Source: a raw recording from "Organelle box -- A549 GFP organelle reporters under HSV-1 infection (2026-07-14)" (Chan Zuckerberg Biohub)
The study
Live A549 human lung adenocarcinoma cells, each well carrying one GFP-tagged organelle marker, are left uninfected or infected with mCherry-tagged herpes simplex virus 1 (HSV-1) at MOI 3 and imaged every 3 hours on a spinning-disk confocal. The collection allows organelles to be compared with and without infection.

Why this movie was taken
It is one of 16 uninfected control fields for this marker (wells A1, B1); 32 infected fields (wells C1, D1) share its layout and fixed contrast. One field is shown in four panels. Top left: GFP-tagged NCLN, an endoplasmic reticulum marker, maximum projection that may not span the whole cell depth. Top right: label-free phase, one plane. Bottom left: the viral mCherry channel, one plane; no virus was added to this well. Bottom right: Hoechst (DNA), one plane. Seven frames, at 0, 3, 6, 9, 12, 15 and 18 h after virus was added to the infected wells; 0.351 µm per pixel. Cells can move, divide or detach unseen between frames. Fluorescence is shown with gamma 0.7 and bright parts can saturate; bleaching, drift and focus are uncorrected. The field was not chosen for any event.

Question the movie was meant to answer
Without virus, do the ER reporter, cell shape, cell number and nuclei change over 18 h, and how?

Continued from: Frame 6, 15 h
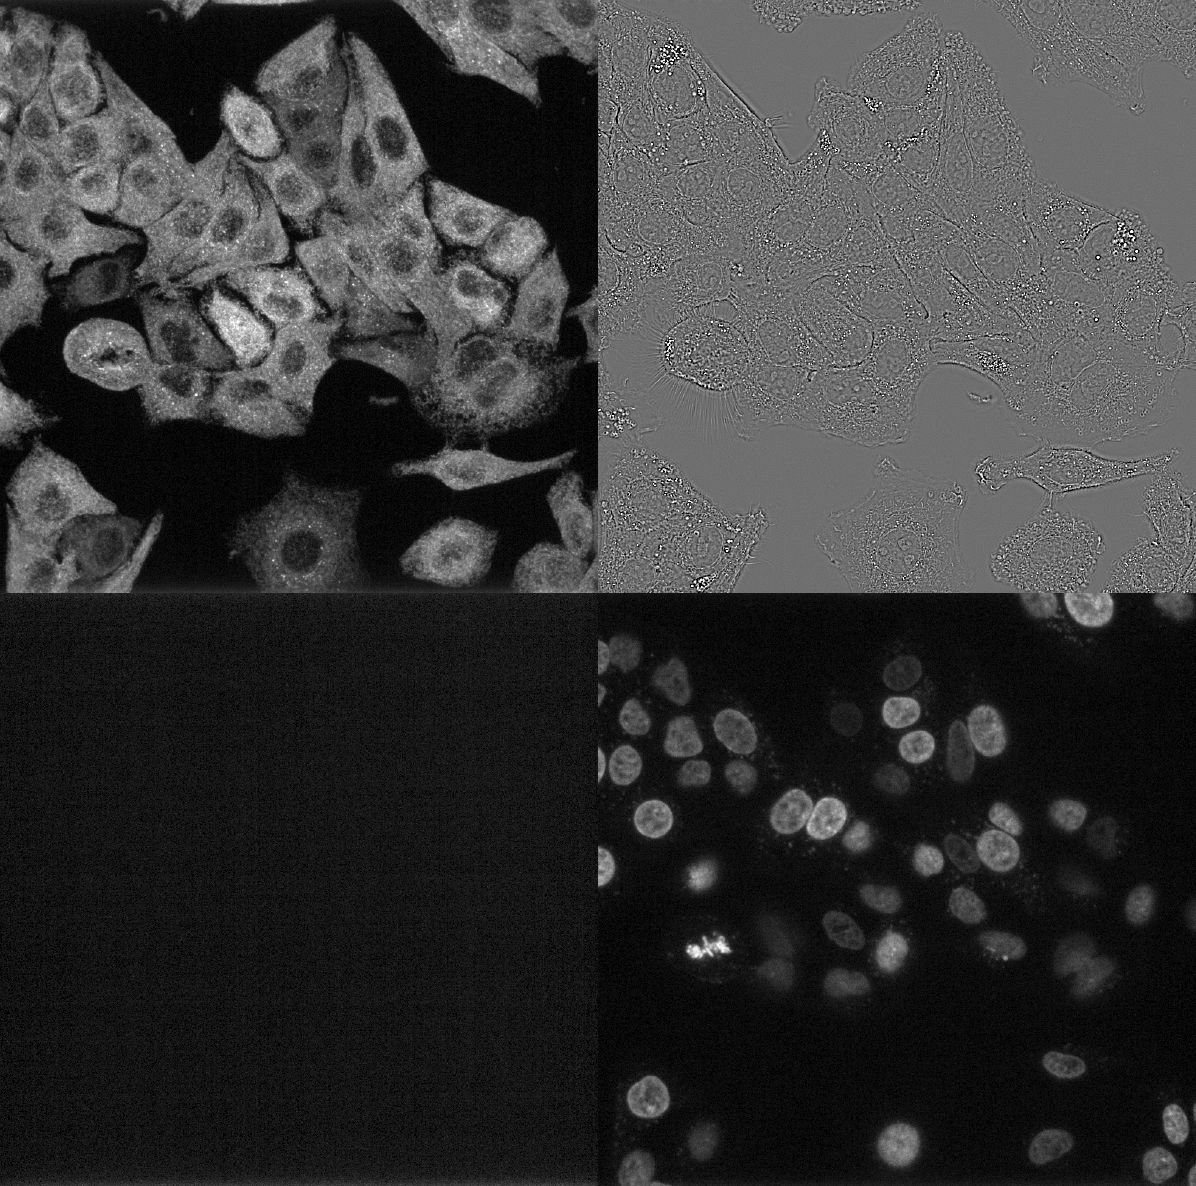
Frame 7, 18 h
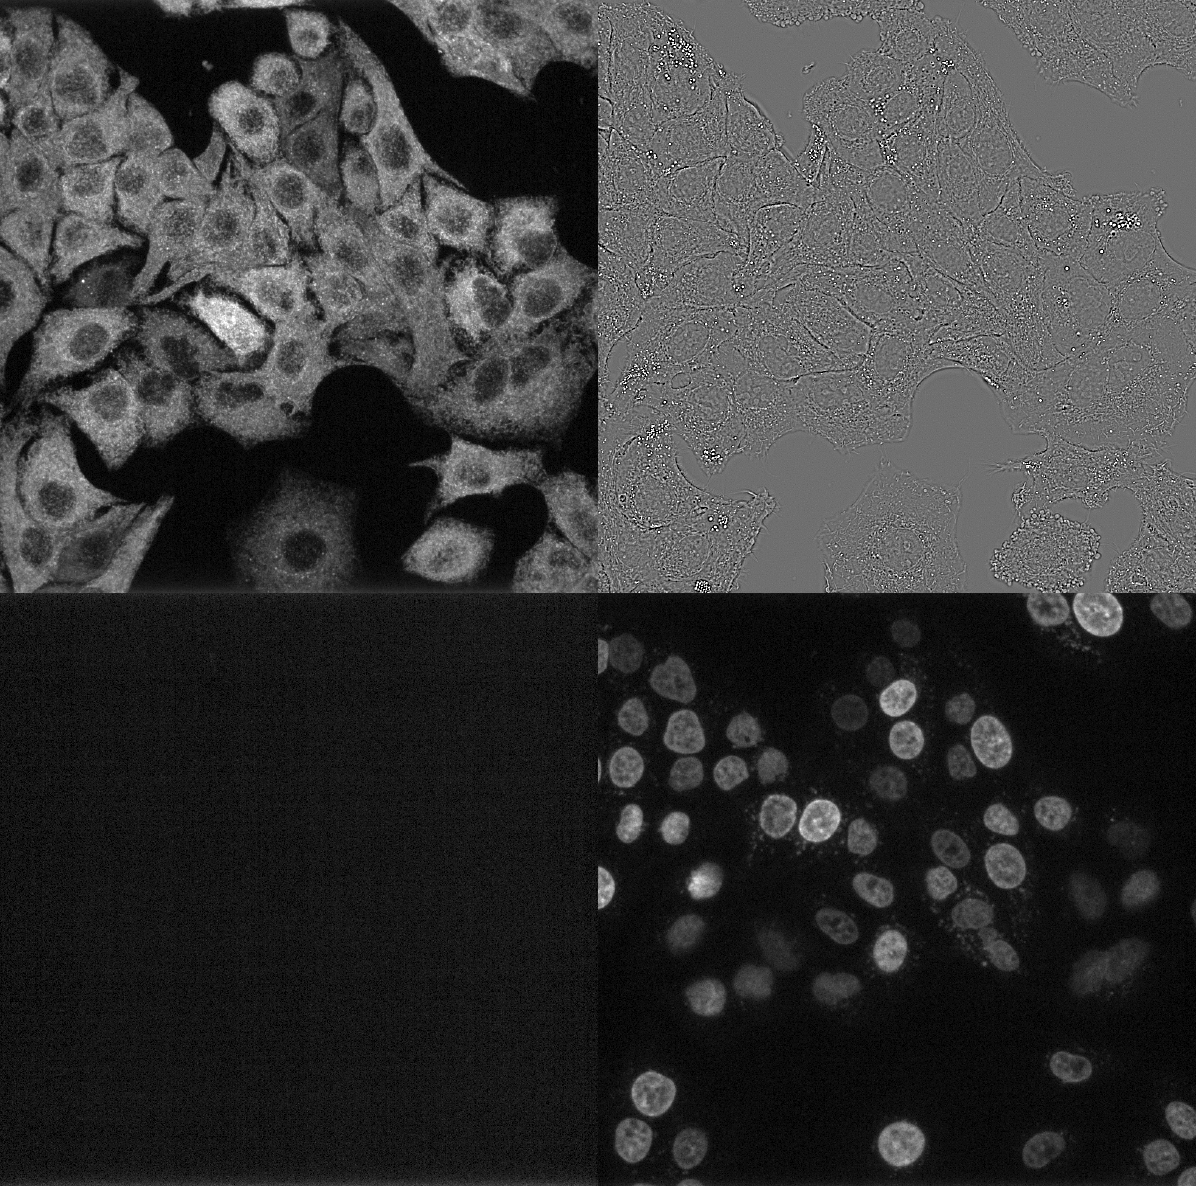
The culture ends the run still growing: the metaphase cell of 15 h has divided, and other divisions have probably finished unseen. Its two daughters sit side by side at the island's lower left, each with an uncondensed nucleus, a pointed outline and NCLN back to a mesh. The broad cell at the island's top has apparently given two small, still-rounded cells. The cell with the narrow nucleus beside it and two cells on the island's left have probably also divided, each replaced by two smaller nuclei. No mitotic figure is visible now, perhaps by chance among so few cells.

The spindle-shaped isolated cell has pulled out into several points with concave edges, a sign of continued adhesion and contractility. The contracted NCLN-poor cell still keeps its one bright, compact nucleus.

Over 18 h nuclei rose from just under forty to about sixty, mostly by division, though migration may contribute, and the area covered by cells grew by about half. NCLN keeps its mesh, but its signal per cell area has fallen by roughly a quarter since 0 h, including in cells that did not divide, while its sum over the field has not fallen. Other uninfected fields fall as much. Spreading of the same ER over more area probably contributes; bleaching or focus could too. Viral mCherry stays undetectable, so none of this needs virus.

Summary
A549 cells adhere, pull on the substrate and migrate, and must round up to divide. Their ER, reported by NCLN-GFP, is reorganised and shared between daughters each time. At 0 h most cells formed a cohesive island, and one pair was finishing mitosis; by 3 h both had interphase nuclei and had flattened. At 6 h an NCLN-poor cell at the lower left rounded on retraction fibres around condensed chromosomes, with ER kept off them. At 9 h one cell was in anaphase and another in telophase; by 12 h both pairs had respread, with NCLN again a mesh around darker nuclei. At 15 h a rounded cell held a ragged metaphase-like chromosome band, and by 18 h its probable daughters were in interphase. Other divisions, in every interval from 3 h on, were inferred from paired smaller nuclei. The island filled gaps and reshaped its edge as cells extended and withdrew processes, and viral mCherry stayed undetectable.

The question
The movie answers this clearly for cell number, shape and nuclei, but only partly for the ER reporter. Nuclei rose from just under forty (0 h) to about sixty (18 h), mainly through division, with some possible migration, and cell-covered area grew by about half. Cells rounded, divided and respread throughout; nuclei condensed, split and re-formed smaller. NCLN kept its interphase mesh, becoming smoother in rounded cells. Its signal per cell area was steady to 3 h and then fell, ending roughly a quarter below the start, also in cells that did not divide; summed over the field it did not fall. Three other uninfected fields dropped by a similar 23 to 29%, so a decline of this size in infected wells cannot be credited to virus. Spreading and dilution probably contribute, but focus and bleaching are uncorrected, and Hoechst also dims by about 40%. Bright NCLN points became only modestly sparser. Three-hour gaps hide most mitotic steps, and a single Hoechst plane makes some nuclei faint.

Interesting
1. The two apparent NCLN-rich sisters in the island's centre (6 h) diverge: one stays compact and bright through 18 h while the other spreads. Poor adhesion, crowding or stress could explain this; thickness alone could raise projected NCLN. I am moderately sure of the divergence, less of its cause. Faster z-stacks with a membrane marker and an ER-stress reporter would test it.

2. Low NCLN appears to persist through division in the lower-left pair (6 to 9 h), suggesting stable differences in expression. I am moderately confident. Lineage tracking with volume-corrected GFP, or sorting and regrowing dim cells, would test it.

3. Fine Hoechst-positive specks lie outside nuclei, clustered near some cells, from 0 to 18 h. They could be mitochondrial DNA, dye in lysosomes, debris or mycoplasma. The specks are clear; their identity is unknown. Mycoplasma PCR and co-staining for mitochondria and lysosomes would distinguish these.

